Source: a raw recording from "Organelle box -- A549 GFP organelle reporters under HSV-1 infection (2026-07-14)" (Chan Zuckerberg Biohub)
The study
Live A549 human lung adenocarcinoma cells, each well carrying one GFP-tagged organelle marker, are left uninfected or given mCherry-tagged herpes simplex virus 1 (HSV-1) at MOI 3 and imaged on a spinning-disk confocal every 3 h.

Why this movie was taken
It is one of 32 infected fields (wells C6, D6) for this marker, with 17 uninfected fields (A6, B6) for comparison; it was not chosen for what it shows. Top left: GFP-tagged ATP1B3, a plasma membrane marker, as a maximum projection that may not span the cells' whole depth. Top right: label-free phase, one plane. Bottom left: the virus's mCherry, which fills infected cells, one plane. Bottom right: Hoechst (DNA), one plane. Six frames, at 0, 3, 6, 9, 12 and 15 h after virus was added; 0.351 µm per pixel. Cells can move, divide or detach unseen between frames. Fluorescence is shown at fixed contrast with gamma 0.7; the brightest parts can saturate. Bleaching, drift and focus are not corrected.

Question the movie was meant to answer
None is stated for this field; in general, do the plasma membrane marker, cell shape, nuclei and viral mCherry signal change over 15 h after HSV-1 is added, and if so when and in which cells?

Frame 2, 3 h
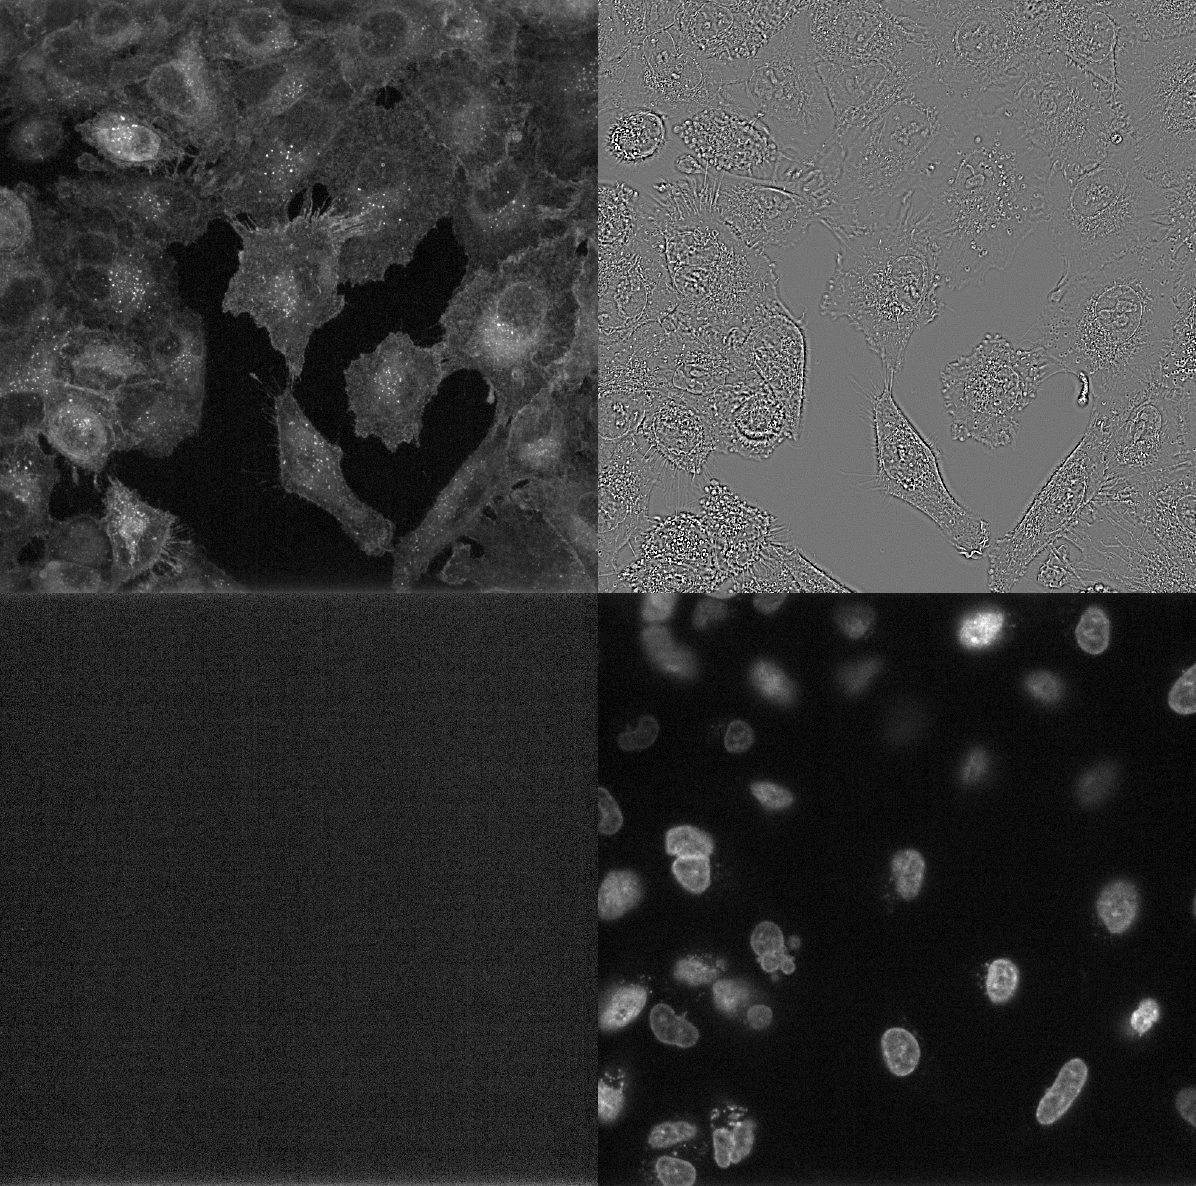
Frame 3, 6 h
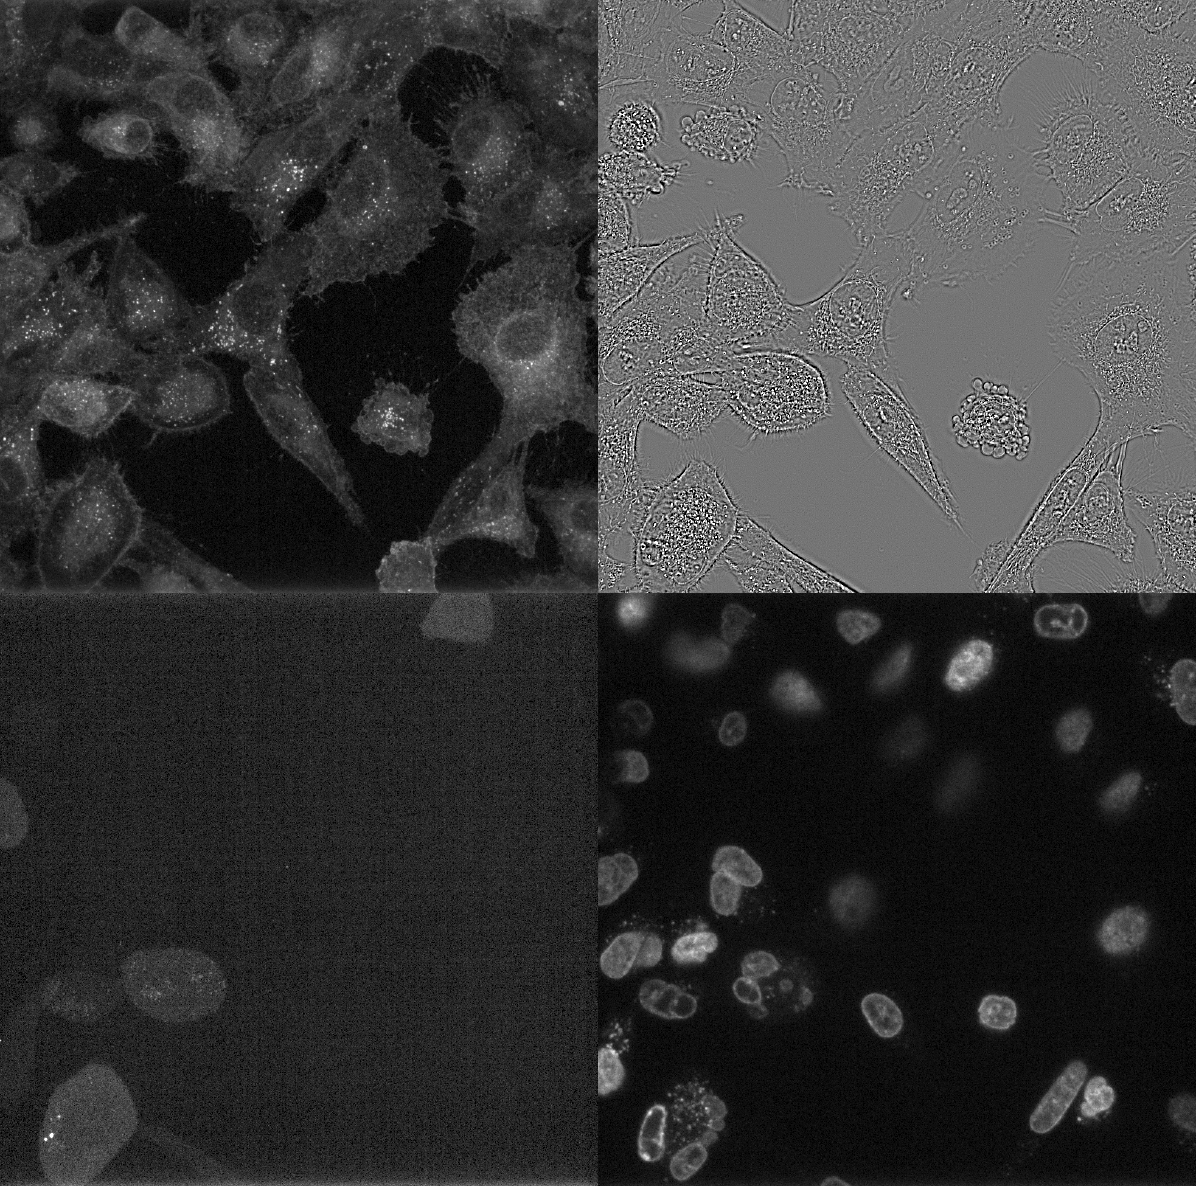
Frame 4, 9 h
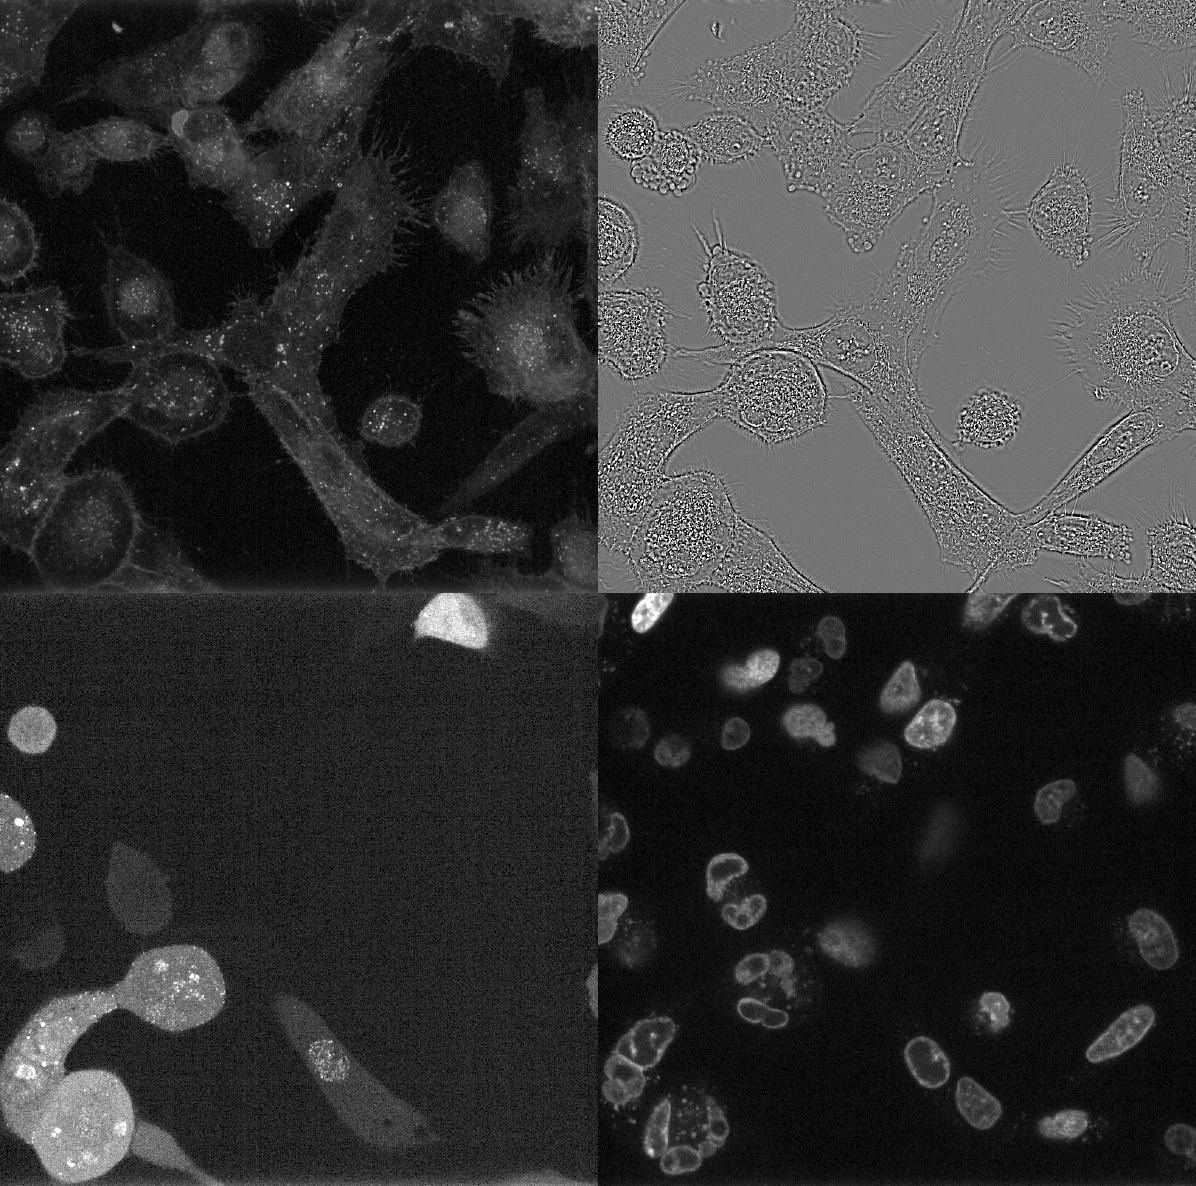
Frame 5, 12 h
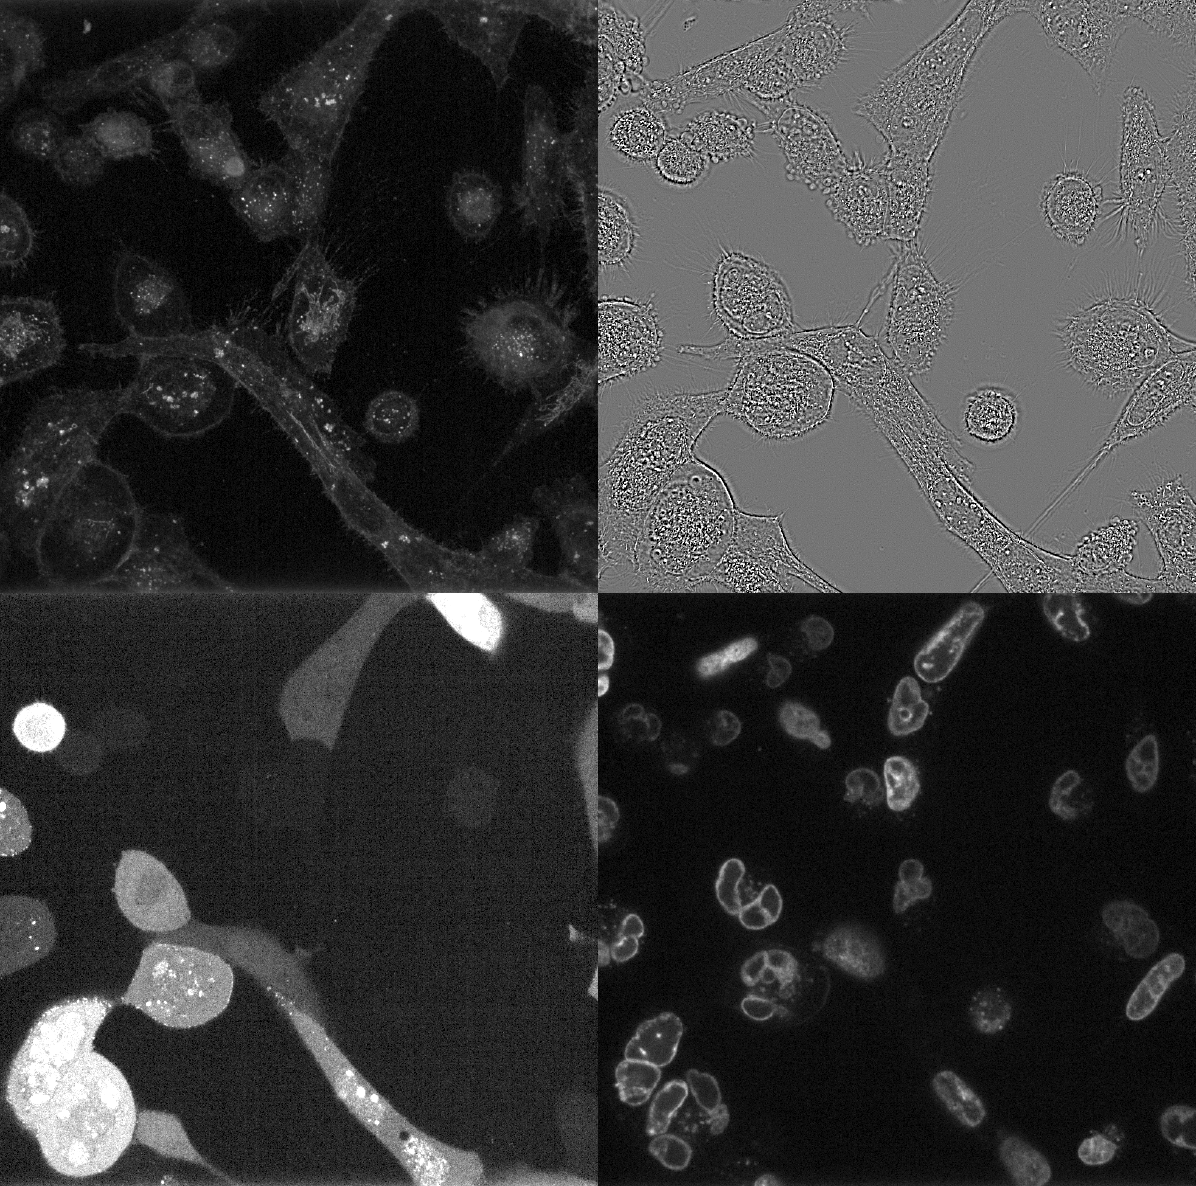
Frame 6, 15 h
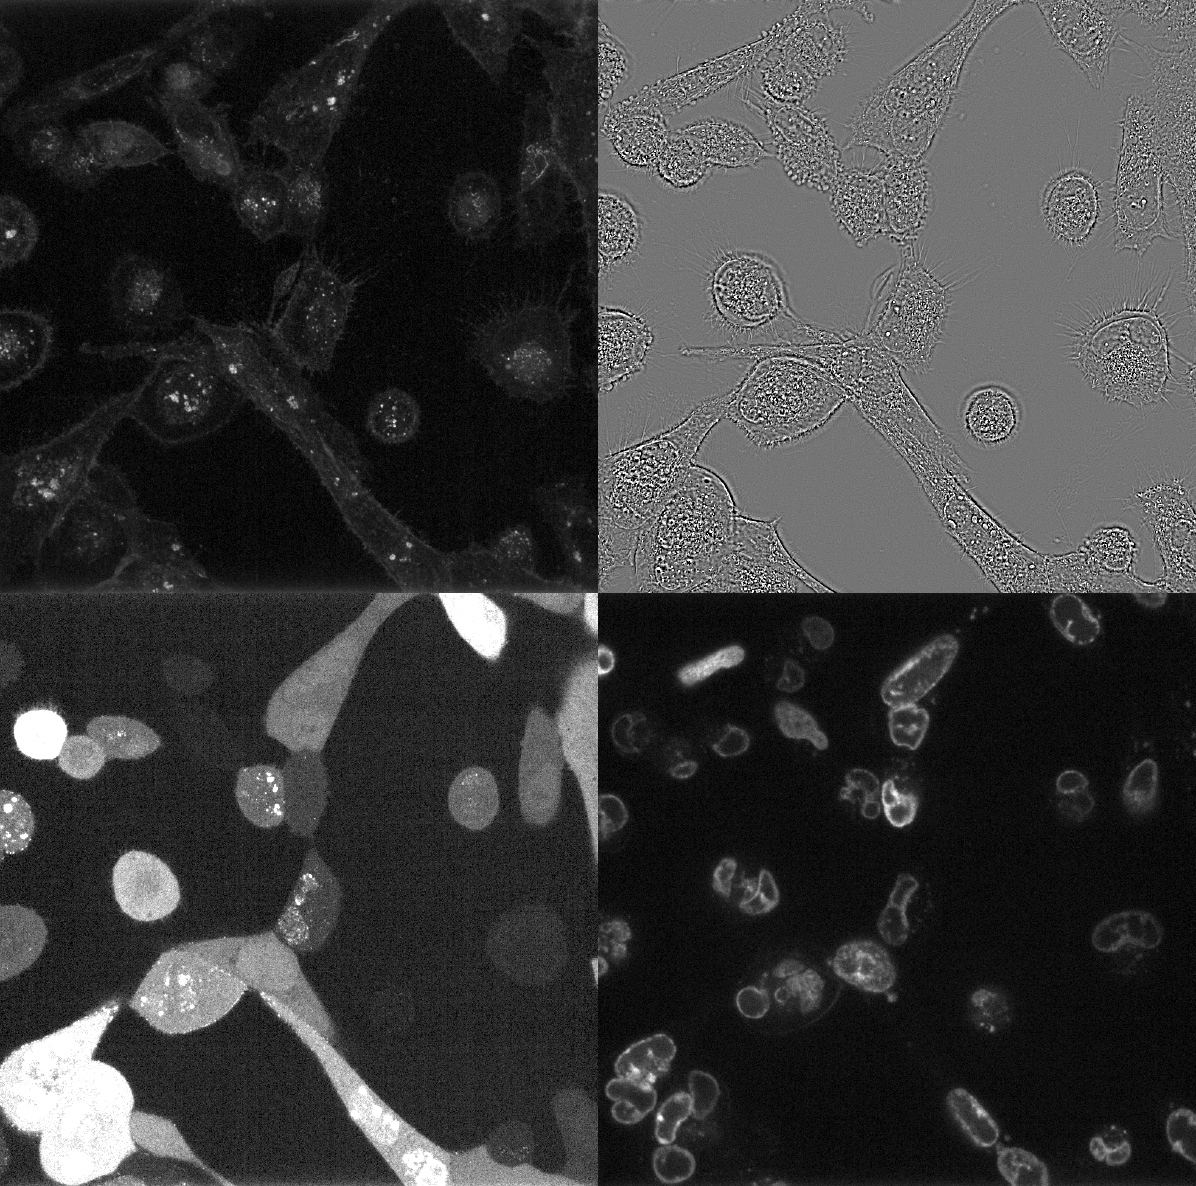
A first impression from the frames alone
Cells retract hours before any visible mCherry, across much of the field. Seen: cover falls from 6 h while most cells are at mCherry background. The large right-hand cell has pulled in to a dense ATP1B3-lined fibre fringe by 9 h but turns faintly positive only at 15 h. Uninfected fields become confluent. Established: HSV-1 particles carry tegument proteins that act before new expression, and infected cells release signals. Inference: retraction may be driven by incoming virion components, early genes preceding the reporter, or paracrine signals; these predict different spatial patterns.

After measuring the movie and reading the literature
Infected-well cells shrink before the virus reporter shows
In wells given herpes simplex virus, 14 of 16 tracked cells whose red virus reporter appeared at 9 h or later had already shrunk in an earlier picture, usually just one 3-h frame earlier, while uninfected cells spread to cover the field; a reporter that shows up late is the likeliest reason.

What the claim needs first: immediate-early staining, mock inoculum, inactivated virus and conditioned medium. None exists in these movies, so the cause is untested. What can be tested is the order of events.

In four HSV-1 fields from two wells, 16 tracked cells became mCherry-positive at 9 h or later. 14 of them had lost at least a fifth of their 3 h area in an earlier frame; one shrank in the same frame and one never did. Ten of the 14 lead by a single 3-h frame, so 'hours before' is secure for only four. Eight further tracks positive at 6 h show no lead, though the 3 h reference prevents one. Of tracks still negative at 6 h, 12 of 18 had shrunk, against 1 of 12 in two uninfected fields. The right-hand cell named by the first reader fits: it pulls in to a fringe of ATP1B3-lined fibres at 9 h, shrinks further by 12 h with red at background, and turns faintly red at 15 h.

Across the main field, ATP1B3 cover scaled to brightness falls from 0.82 at 3 h to 0.55 at 15 h, while two controls reach about 0.95. Phase cover agrees but falls less, and scarcely changes in one field by 9 h. Spreading is already absent from 0 to 3 h in all four infected fields, though the controls were not stated to be mock-inoculated.

Could imaging make this? Red is one plane and GFP a projection, so a flat cell might enter the red plane only when it rounds. All 14 leading nuclei were sharper than the dataset median when shrinkage was scored. Fixed-threshold areas exaggerate shrinkage slightly at 6 h and more from 9 h.

My reading, an inference, is early cytopathic change leading a late reporter. 85 of 97 cells are red by 15 h, and a published immediate-early mCherry HSV-1 appears at 100-300 min in most cells. Evidence against certainty: 12 of 97 cells stay negative, more than expected at MOI 3; the Hoechst rim shift differs at baseline and reverses at 15 h; and from 6 to 9 h cover loss is greater near red cells in 3 of 4 fields, 2 of 4 from 3 to 6 h, a confounded test that leaves paracrine signalling open.

The nearest paper opened images HSV-1 cytopathic effect live, without this per-cell order in the passages read. The practical point is that mCherry-negative cells in these fields should not be assumed uninfected.

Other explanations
1. Incoming virion components without new viral expression (about 8%). For: control-like spreading is already absent from 0 to 3 h in 4 of 4 infected fields. Against: 3 h allows immediate-early expression; most cell shrinkage is later. Not tested directly.

2. Paracrine signal (about 7%). For: HSV paracrine effects on host DNA synthesis are published; from 6 to 9 h, cover loss is higher within 20 um of mCherry-positive cells than at 20-50 um in 3 of 4 fields (0.39/0.29, 0.37/0.16, 0.38/0.33; reversed 0.33/0.38). Against: from 3 to 6 h only 2 of 4 fields show that order. The test is poor: ground vacated by positive cells themselves falls in the near bin, and loss was not assigned to negative cells. A well-wide factor is untested.

3. Inoculum, medium or handling rather than virus (about 8%). For: controls are 'uninfected', not stated as mock-inoculated; the 0-3 h difference precedes all reporter. Against: retraction is progressive and followed by reporter in the same cells.

4. Imaging effect as a full account (about 5%). Red is one plane and GFP a projection; early nuclei are often out of focus, so a flat cell may enter the red plane only on rounding. Against: all 14 leading tracks were in focus at shrinkage. Fixed-threshold dimming inflates areas lost, mainly after 6 h.

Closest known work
Nearest: PMC6249643 (opened at keyword passages). Label-free live imaging of cytopathic effects in HeLa cells with vaccinia, HSV-1-GFP (MOI 10) and rhinovirus. Same: live morphology with a reporter virus. Differs: the early contraction described is for vaccinia; HSV-1 is reported as a late rise in refractive-index gradient; I found no HSV contraction-to-reporter lag in the passages read. Left as new: only the per-cell order, shrinkage then mCherry, in A549 cells with this reporter.

PMC5671993 (opened at keyword passages): HSV-1 with CMV-driven mCherry; onset mostly 100-300 min, varying by more than 3 h between cells. No cell area measured in the passages read; reporter much earlier than here.

PMC4621119 (opened at keyword passages): paracrine activation of DNA synthesis in uninfected cells ahead of HSV. Same: an effect in advance of infection. Differs: not cell shape.

PMC8500954 (opened at keyword passages): HSV-1 raises active RhoA and stress fibres in trabecular meshwork cells; a possible contractile mechanism, different cells, no single-cell timing in the passages read.

PMC13431605 (abstract only): HSV-1 US3 drives F-actin remodelling.

PMC6570482 (opened): HSV-1 single-cell live imaging with ICP4-YFP; the keyword search matched nothing about morphology.

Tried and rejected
Fixed-threshold GFP cover was rejected as the headline because GFP dims; replaced with a brightness-scaled threshold and phase cover. Cell areas in a check and the tracks still use a fixed threshold and were not redone. The distance test is mixed and confounded, so it is not used for or against a paracrine cause. Hoechst rim change was demoted: baseline differed at 0 h and the trend reversed at 15 h. Several tracks re-expand after turning red; some of this is the red signal entering the mask. Red detection worked in the same measurement (positives up to about 900 units). Tracks positive at 6 h cannot show the lag. Complete tracks favour cells that move little. Searches for HSV rounding, adhesion and ATP1B3 found nothing closer.

